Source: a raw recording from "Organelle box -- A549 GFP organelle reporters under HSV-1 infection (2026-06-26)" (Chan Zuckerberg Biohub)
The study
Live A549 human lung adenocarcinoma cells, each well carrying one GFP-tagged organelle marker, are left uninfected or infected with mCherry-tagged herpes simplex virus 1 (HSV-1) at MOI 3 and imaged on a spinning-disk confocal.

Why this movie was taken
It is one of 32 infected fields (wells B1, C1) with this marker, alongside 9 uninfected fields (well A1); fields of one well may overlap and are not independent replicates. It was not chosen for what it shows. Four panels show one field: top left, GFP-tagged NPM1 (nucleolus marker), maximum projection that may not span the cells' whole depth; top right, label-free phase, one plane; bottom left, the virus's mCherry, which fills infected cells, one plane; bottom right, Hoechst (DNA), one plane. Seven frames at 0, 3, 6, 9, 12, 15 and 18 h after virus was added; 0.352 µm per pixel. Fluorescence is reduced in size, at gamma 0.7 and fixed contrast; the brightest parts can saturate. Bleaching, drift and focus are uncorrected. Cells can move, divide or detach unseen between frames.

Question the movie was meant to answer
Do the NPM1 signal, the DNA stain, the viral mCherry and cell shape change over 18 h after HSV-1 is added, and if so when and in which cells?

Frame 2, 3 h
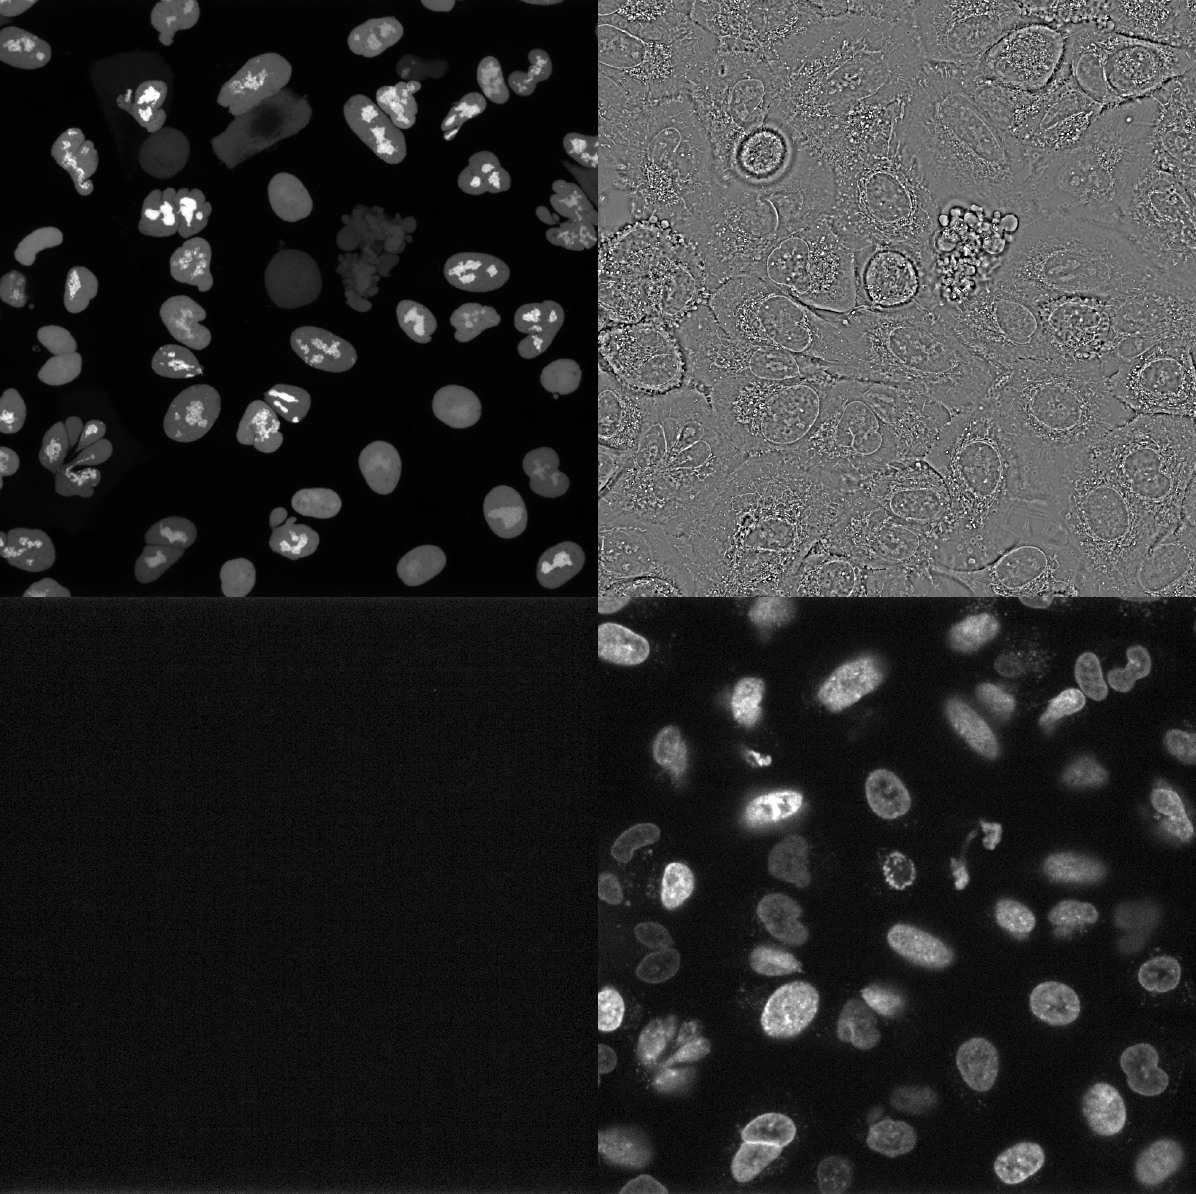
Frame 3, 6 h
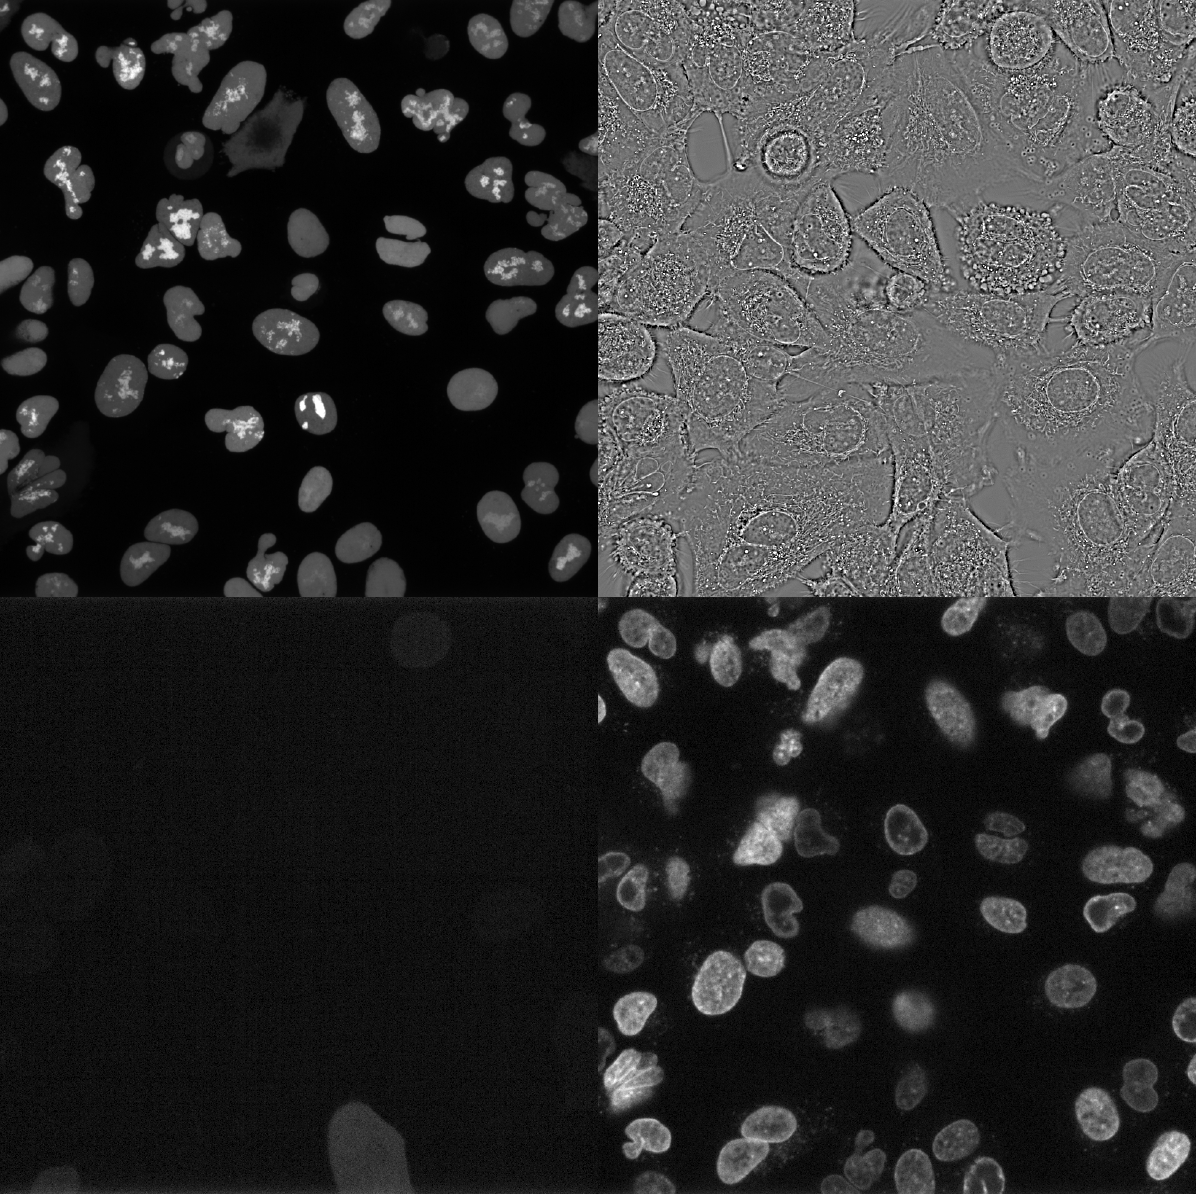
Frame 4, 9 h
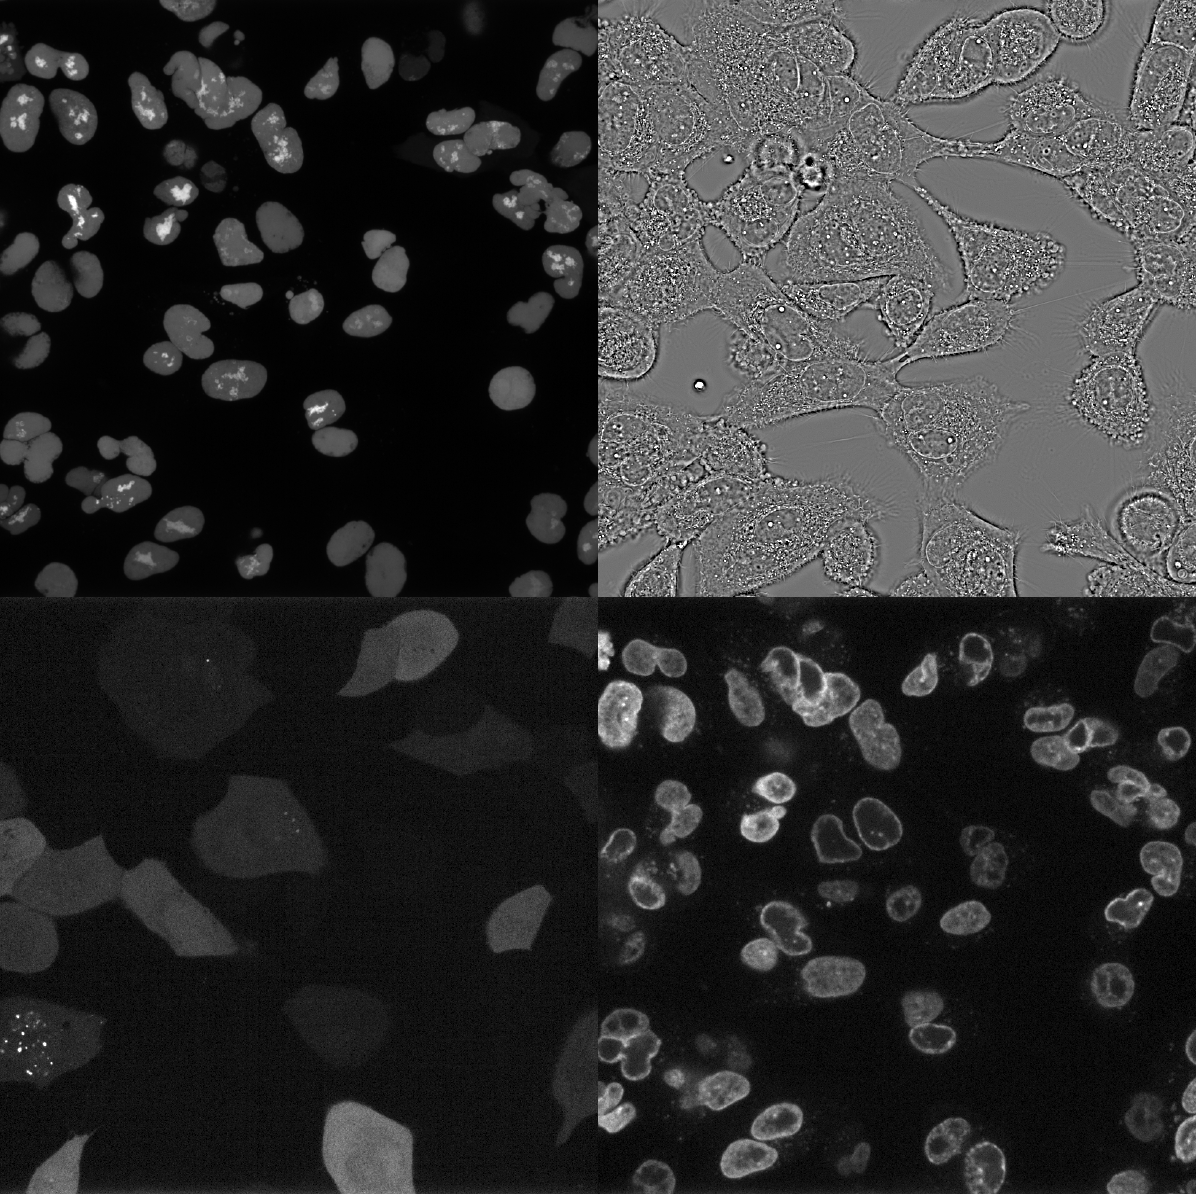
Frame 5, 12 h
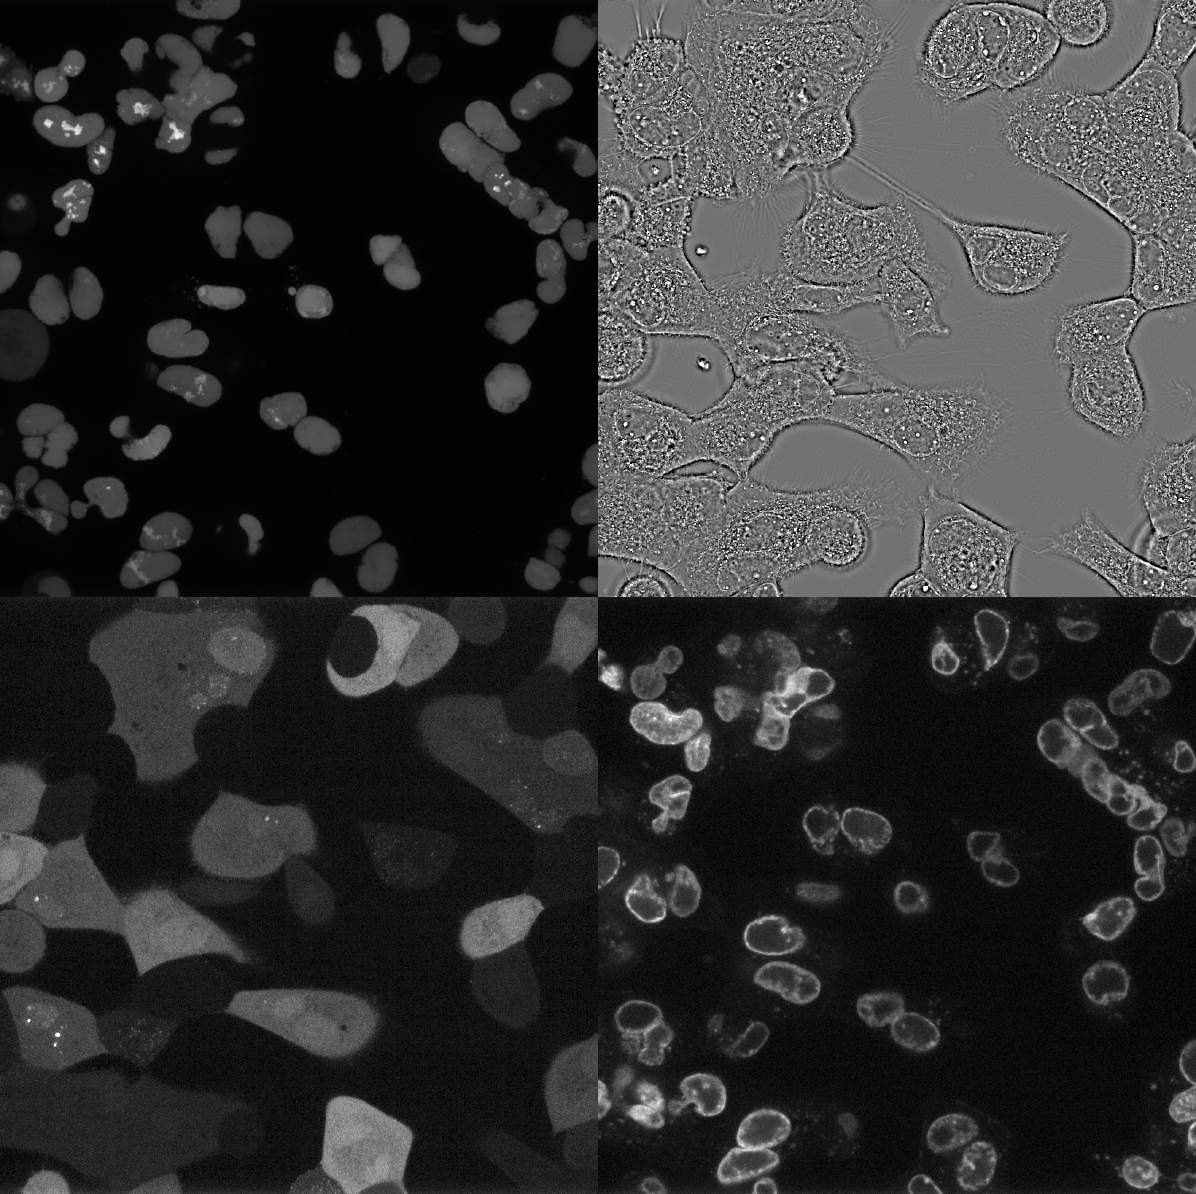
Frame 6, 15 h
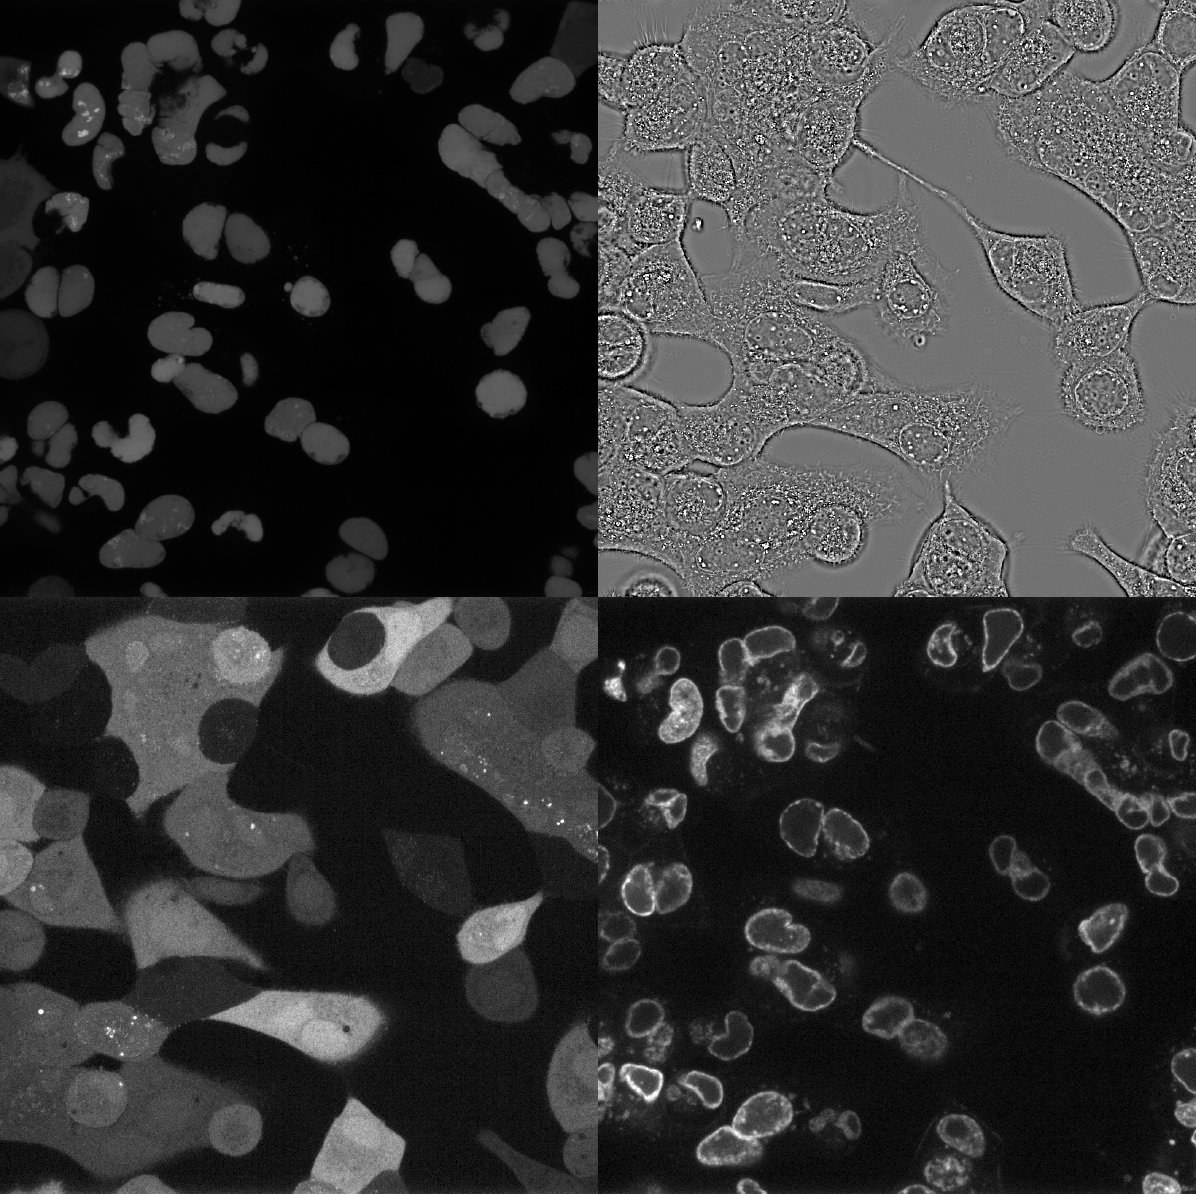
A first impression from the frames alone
A natural heterokaryon: one nucleus loses its nucleolus after coming to share cytoplasm with a diffuse-NPM1 nucleus. Seen: at 6 h the two nuclei are well apart, one with a compact bright nucleolus and one diffuse. At 9 h they touch inside one weakly mCherry-positive cell and still differ. At 12 h the bright nucleolus is reduced to small fragments, and by 15 h both nuclei look alike. Known: NPM1 shuttles between nucleus and cytoplasm, and HSV-1 UL24 is implicated in NPM1 redistribution. Inference: the nuclei share cytoplasm before their nucleoli match, so nucleolar state is at first nucleus-autonomous. It may then be converted by viral proteins imported from the partner's cytoplasm, which would let fusion spread nucleolar disruption without a genome entering each nucleus. Independent infection of both nuclei is the plain alternative.

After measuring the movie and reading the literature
Nuclei in one herpes-infected cell lose nucleoli asynchronously
In one herpes-infected cell that probably formed by fusion, one nucleus still had its nucleolus and evenly filled DNA when its neighbour had lost both, and it then changed in the same way over 3-6 hours; why it changed was not tested.

Three things could not be tested here: whether the late nucleus held a viral genome before fusion, the moment of fusion, and whether fusion changed its pace. The data have no viral DNA marker, no membrane label and one frame per 3 h.

What is seen in this one cell matches the first reader's account. Two nuclei about 27 µm apart at 6 h touch at 9 h. One has a bright nucleolus (contrast 4.5) and the other is diffuse (1.1). The bright one falls to 1.65 at 12 h (1.99 by fixed disk) and 1.3 at 15 h. A phase boundary separates them at 3 h; by 9 h viral mCherry is even across both nuclei and the cytoplasm, and both nuclei keep matched mCherry through a more than tenfold rise. Fusion is well supported, though inferred.

The DNA stain adds a second difference. At 9 h the diffuse nucleus has DNA at its rim, and the bright one is filled. By 12 h the bright nucleus's centre has dropped from 183 to 59. This fits a replication compartment, and so a genome in that nucleus, but indirectly: only 3 of 5 lagging nuclei in shared cells cleared their centres, and the partner's own ring later faded.

Different nuclei in one mCherry outline were seen in 3 of 3 other infected movies. In C_1_11 four nuclei at 9 h read 2.26, 1.44, 1.41 and 2.45; at 12 h all are 1.25 or below. In B_1_9 one nucleus at 5.24 sits with one at 1.07 at 6 h; the first falls to 2.10 at 9 h but keeps foci (1.80 at 12 h, 2.06 at 15 h), so it does not fully match its partner. The B_1_2 pair is weak (1.67 and 1.22 at 6 h).

Timing cuts both ways. NPM1 loss is common without reference to fusion: 12 of 23 tracked nucleolar nuclei lost contrast between 9 and 12 h, against 1 of 31 uninfected. Yet only 3 of 12 starting above 2.5 did, and none of 4 starting above 3, so the target was fast. Hastening by the partner is therefore open; the pair-synchrony test I first ran is withdrawn, because segmentation splits contaminated it.

NPM1 dispersal by HSV-1 with UL24 involved is known (PMC3019417), and onset spread above 3 h between cells is published. What remains is a small addition: nuclei sharing an infected cell can be at different steps. Spread of nucleolar loss without a genome is neither shown nor excluded.

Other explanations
1. A genome already in B, with fusion speeding the change through imported viral proteins or extra capsids: about 18%. For: B's fast loss (above) and C_1_11 nuclei falling 2.26 to 1.25 and 2.45 to 1.10 in 3 h. Against: few cases, no clean unfused comparison.
2. Conversion by the partner's proteins with no genome in B (the reader's proposal): about 12%. For: same speed; ICP4 alone can fluidise a nucleus (PMC12262588). Against: B's own DNA clearing, indirect. Not excluded.
3. Overlapping unfused cells: about 4%. Against: uniform mCherry over both nuclei through a >10-fold rise. No membrane label.
4. Wrong identity link from 6 to 9 h, or a cell binucleate earlier: about 6%. A border at 3 h and no other candidate nucleus argue against; movement up to 18 µm leaves room.
Artefact: GFP is a maximum projection, so a focus shift cannot easily remove B's nucleolus while D beside it is steady, but a stack missing part of B could lower its contrast. Hoechst and mCherry are single planes; B is blurred at 6 h. Display gamma and saturation compress B's early contrast rather than create the loss. Bleaching would hit both nuclei. The 3 h sampling hides the order of fusion and NPM1 loss.

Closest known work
Nearest opened: PMC3019417: HSV-1 disperses B23/NPM1, UL24 is involved and sufficient. Same nucleolar change; no fused cells or per-nucleus timing in that abstract. Left as new: only that nuclei sharing one infected cell can be at different steps, in a few cells.
PMC10535440 (passages): UL24 disperses nucleolin and B23, shuttles when expressed alone, and NES mutants form syncytia. Makes import plausible; nuclei within a syncytium not compared in passages read.
PMC5671993 (passages): onset of gene expression varies by more than 3 h between cells at MOI 5. Same asynchrony, between cells.
PMC5473834 (passages): late chromatin margination around the replication compartment. No syncytia in passages read.
PMC12262588 (passages): ICP4 alone fluidises nuclei.
PMC13757682 (passages): review of nuclear remodelling including NPM1.
PMC13556964 (keyword search): syncytial HSV-1 review; nothing on nuclear asynchrony found. PMC6546242: no match.

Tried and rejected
- Pair-synchrony test (same-mCherry 3/42 discordant v different-mCherry 5/14 at 12 h, Fisher p=0.018; p=0.08 v far pairs 52/283; 6/23 v 27/107 at 9 h). Withdrawn: I looked at all 23 same-mCherry pairs at 9 h. Of the 6 scored discordant, 3 look like two nuclei in one mCherry cell (target; B_1_9 at 212,554, weak at 1.73; B_1_2 at 437,97) and 3 do not (one split nucleus, one faint body, one doubtful). Other pairs in the 23 are also split nuclei. The 12 h pairs were not checked by eye.
- NPM1 contrast against Hoechst ring in all nuclei: loose. Rings in 12/67 nucleolar and 23/65 diffuse nuclei at 9 h; 8/39 and 49/103 at 12 h. Hence ring absence is not proof of no infection.
- Tracked fused versus unfused nuclei: the 'near equal-mCherry' flag includes unfused mCherry-negative neighbours, and B itself moved too far to be tracked. Of nuclei starting above 2.5 at 9 h, 1/3 without and 2/9 with a flagged neighbour lost contrast: too few and too mixed to test hastening.
- Nucleoplasmic GFP equalisation as a fusion clock (177/259 at 6 h, 177/208 at 9 h, 167/184 at 12 h, 139/171 at 15 h): confounded by NPM1 release, and the gap reopens.

